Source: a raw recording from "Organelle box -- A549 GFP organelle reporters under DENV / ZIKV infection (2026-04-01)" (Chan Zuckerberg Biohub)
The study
Live human lung adenocarcinoma cells (A549), each well carrying one GFP-tagged organelle marker, are filmed uninfected or after addition of Dengue or Zika virus, in two wells per condition, on a spinning-disk confocal.

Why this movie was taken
It is one of 16 uninfected control fields with this marker (wells C1 and C2; this one is C1), collected for comparison with 17 Dengue and 17 Zika fields; nobody chose it for what it shows. Left panel: GFP-tagged EEA1, a marker for early endosomes, as a maximum projection that may not span the cells' whole depth, reduced in size, gamma 0.7, fixed contrast; the brightest parts can saturate. Right panel: label-free phase of the same field, one plane, reconstructed from brightfield. No channel marks nuclei, membranes or infection. Scale 0.352 µm per pixel (each panel about 210 µm wide). Only 4 frames, at 0, 6, 12 and 18 h after the first frame, so cells can move, divide or detach unseen between frames. Bleaching, drift and focus are not corrected. Fields of one well may overlap and are not independent replicates.

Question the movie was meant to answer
Without virus, how do the EEA1 signal and the cells' number, shape and arrangement compare from frame to frame over 18 h, and does anything change?

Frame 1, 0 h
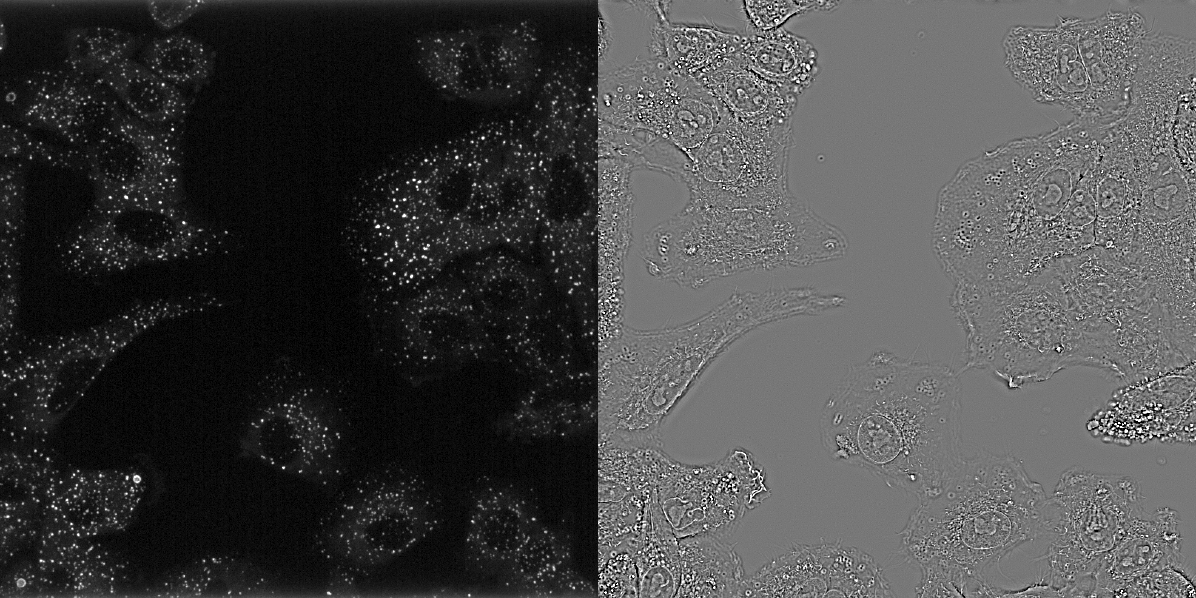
These A549 cells are sorting what they take up through early endosomes, and EEA1-GFP marks that compartment. From other work, EEA1 binds Rab5 and the lipid PI3P on early endosome membranes and tethers them for fusion; cargo is then recycled to the surface or sent toward lysosomes. Dengue and Zika viruses enter cells by endocytosis, so this uninfected field is a baseline for how much endosomes and cells change on their own over 18 h.

At the start the endosome population looks dispersed and ordinary. Each cell holds many separate EEA1 puncta over a faint haze, probably cytosolic EEA1, while nuclei stay largely dark. Puncta surround the nucleus and reach far into the periphery, lining the long process of the elongated cell on the left almost to its tip. The large spread cell at the edge of the right-hand island carries brighter puncta than its neighbours, from higher expression, larger endosomes or both. A few bright rings could be enlarged endosomes or macropinosomes, though one frame cannot settle this.

The culture is subconfluent: flat cells form islands with thin, spread margins, separated by open substrate they could move or grow into. One compact, densely granular cell at the right may be retracted or stressed. I see no clear mitotic figure.

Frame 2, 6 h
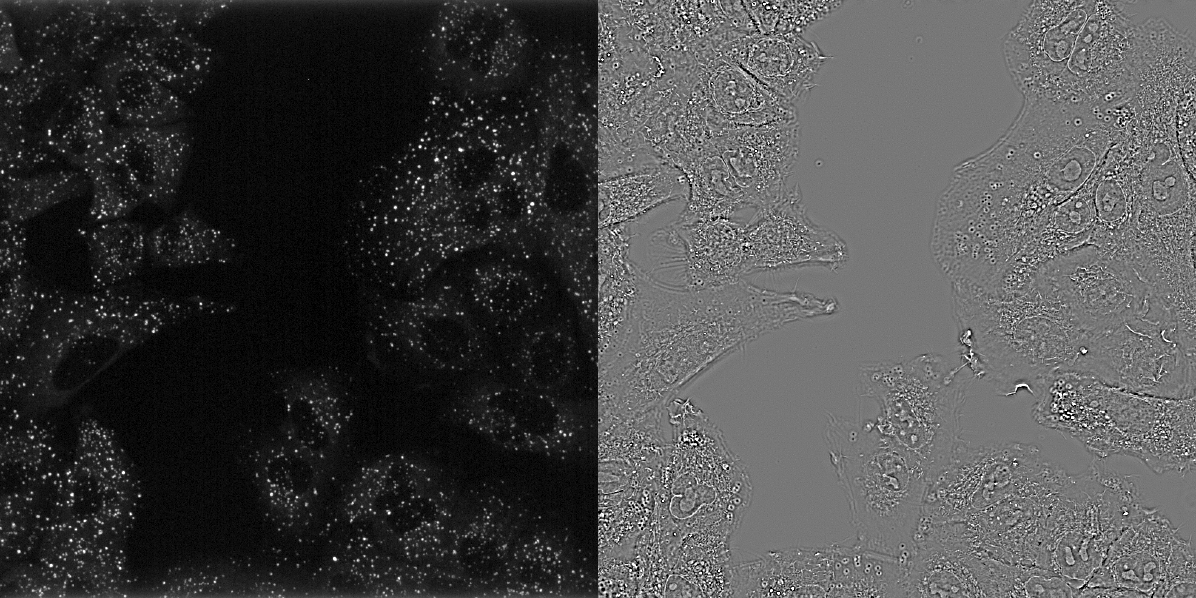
The culture is growing and its cells are re-spreading, while the early endosome compartment keeps its dispersed pattern. Bare substrate falls from about 36% to 27% of the field. The central cell, with one nucleus at 0 h and thin margins already touching its neighbours, has been replaced by two adjoining smaller cells, and the triangular cell above the elongated one by another such pair. This upper pair has probably just divided: both cells are dense, neither shows a clear nuclear outline, retraction fibres trail from one, and a refractile spot, perhaps a midbody, lies at their junction. The central pair already has nuclei with nucleoli, so a neighbour moving in remains possible there. Each member of these pairs holds many EEA1 puncta, as expected if endosomes were shared between daughters and kept forming by new uptake and fusion.

The elongated cell has broadened around its nucleus while its process tip stays in nearly the same place; its puncta are sparser and somewhat brighter, perhaps from fusion or from spreading and focus. The lower-left cell has changed shape, and its bright ring is no longer seen, so that structure was not a lasting feature there. The compact granular cell at the right now appears flattened, arguing against it having been dying. The right-hand island retains its strongly labelled cell.

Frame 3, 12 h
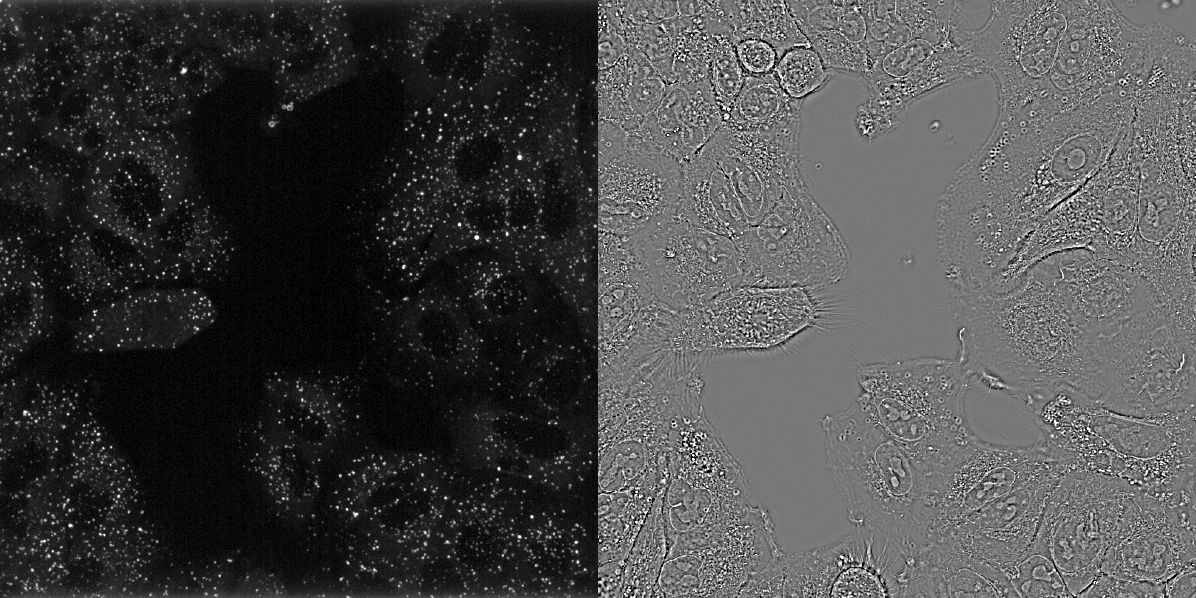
The cells are closing the open substrate, now about 17% of the field, while some contract and probably divide. The elongated cell, if it is the same one, has drawn its body toward its former process tip and become compact, leaving fine retraction fibres at both ends. Its dark nucleus is gone: diffuse EEA1-GFP fills the middle as strongly as the cytoplasm, while nuclei of flat cells show clearly less, and most puncta sit near the edge, especially at the tip end. That fits early mitosis, when the nuclear envelope breaks down and cytosolic protein enters the nuclear space; in other human cells EEA1 endosomes also stay largely off the spindle (PMC6163544). A thicker cell with haze projected over its nucleus could look similar, and I cannot make out chromosomes.

Two adjacent round cells in the upper-left island may be new daughters, and another rounds up at the bottom edge. Cells now bridge the top of the gap, and one pushes a ruffled tip into it carrying bright EEA1 rings about 2 µm across, possibly macropinosomes formed at the ruffles. The central pair remains, its margin and the right-hand cells now enclosing a small pocket. The pair above the elongated cell has spread into a broad margin and shows distinct nuclei, as expected after a recent division. Elsewhere early endosomes stay numerous and dispersed, so the endosomal changes are local and accompany changes in cell shape or edge activity.

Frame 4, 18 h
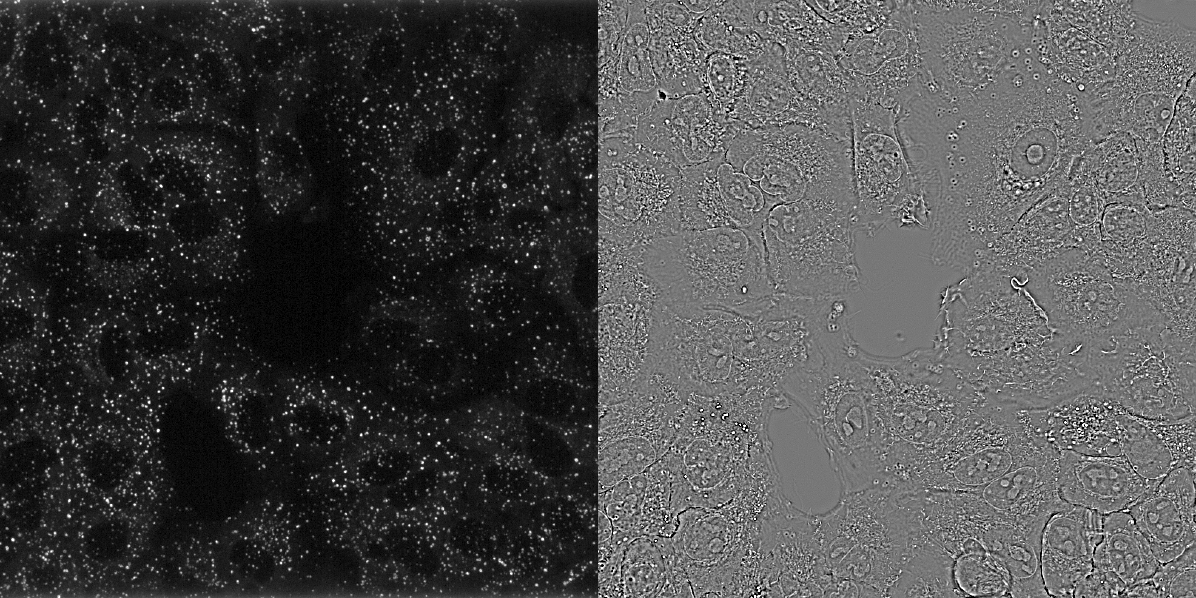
The cells have nearly closed the gap, leaving two small pockets of bare substrate in it, through continued spreading, migration and probably division; only about 4% of the field is still bare. Where the compact elongated cell lay, two dark, EEA1-excluding nuclei now adjoin in flat cytoplasm with many puncta, probably two cells. That strengthens the mitosis reading, with envelopes re-formed and endosomes present in both probable daughters, although neighbours could have moved in unseen. These cells now meet the pair below, splitting the former gap in two. From above, a narrow cell, probably the one with the ruffled tip at 12 h, has advanced into it; its tip is still ruffled but no longer carries bright EEA1 rings. The large right-hand cell has extended a thin margin.

The round pair in the upper-left island is no longer distinct, consistent with re-spreading after division. A rounded cell near the bottom edge and compact cells at the lower right suggest continued division or crowding.

Early endosomes remain numerous and dispersed, without general perinuclear clustering, and typical puncta are as bright as at 0 h, so bleaching was slight. Only the large cell's brightest puncta have become fewer, frame by frame, perhaps as it spreads, as its largest endosomes shrink or divide, or as focus there shifts. Without virus, then, cell arrangement changes far more than the EEA1 pattern in this one field.

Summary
EEA1 marks early endosomes, where, from other work, incoming vesicles fuse before cargo is recycled or sent toward lysosomes. These cells kept that compartment as many scattered puncta around mostly EEA1-poor nuclei while the culture filled its open substrate. At 0 h the cells formed islands around a wide gap, with a central cell whose thin margins already touched its neighbours. By 6 h two smaller cells had replaced the central cell, and another pair the cell above the elongated one; the second pair looked newly divided, with retraction fibres and no clear nuclei. By 12 h cells bridged the top of the gap, and the elongated cell had become compact, with retraction fibres, diffuse EEA1 and no dark nucleus. By 18 h two dark nuclei in flat, puncta-filled cytoplasm occupied that place, supporting division without proving it. Spreading, migration and probable divisions had by then reduced the gap to two pockets. Endosomes persisted through this remodelling, presumably by continuing uptake and fusion and by sharing between daughters.

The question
Largely answered for this field. The cells clearly change: bare substrate falls from about 36% to 27%, 17% and 4% of the field, nuclei counted by eye rise from about 28 to about 50, and many cells change shape. Division and immigration both could add cells, and 6 h intervals cannot separate them. EEA1 stays punctate and dispersed in all four frames, without general perinuclear clustering or lasting enlargement. Puncta per cell-covered area hold steady to 12 h and are about a tenth higher at 18 h, a small late rise also seen in two other uninfected fields, one from each well; it may reflect crowding. Typical puncta brightness does not fall, so bleaching is slight. The local departures are the diffuse signal in the compact cell, bright rings at ruffled edges, and a gradual loss of the brightest puncta in the large right-hand cell. Uninfected fields alone cannot show any virus effect.

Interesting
1. Bright EEA1 rings about 2 µm across coincide with ruffled or granular cell edges, in the lower-left cell at 0 h and at the tip of the cell entering the gap from above at 12 h, and each is gone 6 h later. They could be macropinosomes, which acquire early endosome markers (PMC8325962), formed at active margins. Confidence is low to moderate; test with fluorescent dextran, fast imaging and a macropinocytosis inhibitor.

2. Diffuse EEA1 fills the compact cell's middle at 12 h as strongly as its cytoplasm, with most puncta near its edge. Mitosis could admit cytosolic EEA1 to the nuclear space, and EEA1 endosomes stay largely off the spindle in other cells (PMC6163544). Confidence is moderate, since cell thickness could mimic this; test with a chromatin marker, z-stacks and minute-scale imaging.

3. The large right-hand cell keeps a broad margin with phase-visible vacuoles or droplets, and begins with unusually strong puncta whose brightest members dwindle over 18 h while puncta elsewhere do not. It may simply express more EEA1-GFP, since excess EEA1 can enlarge endosomes (PMC3673817). Senescence is possible, but its nucleus is no larger than some neighbours', giving no sign of polyploidy. Confidence is low, though its single large nucleolus makes its identity across frames likely; test expression per cell, senescence markers and endogenous EEA1.

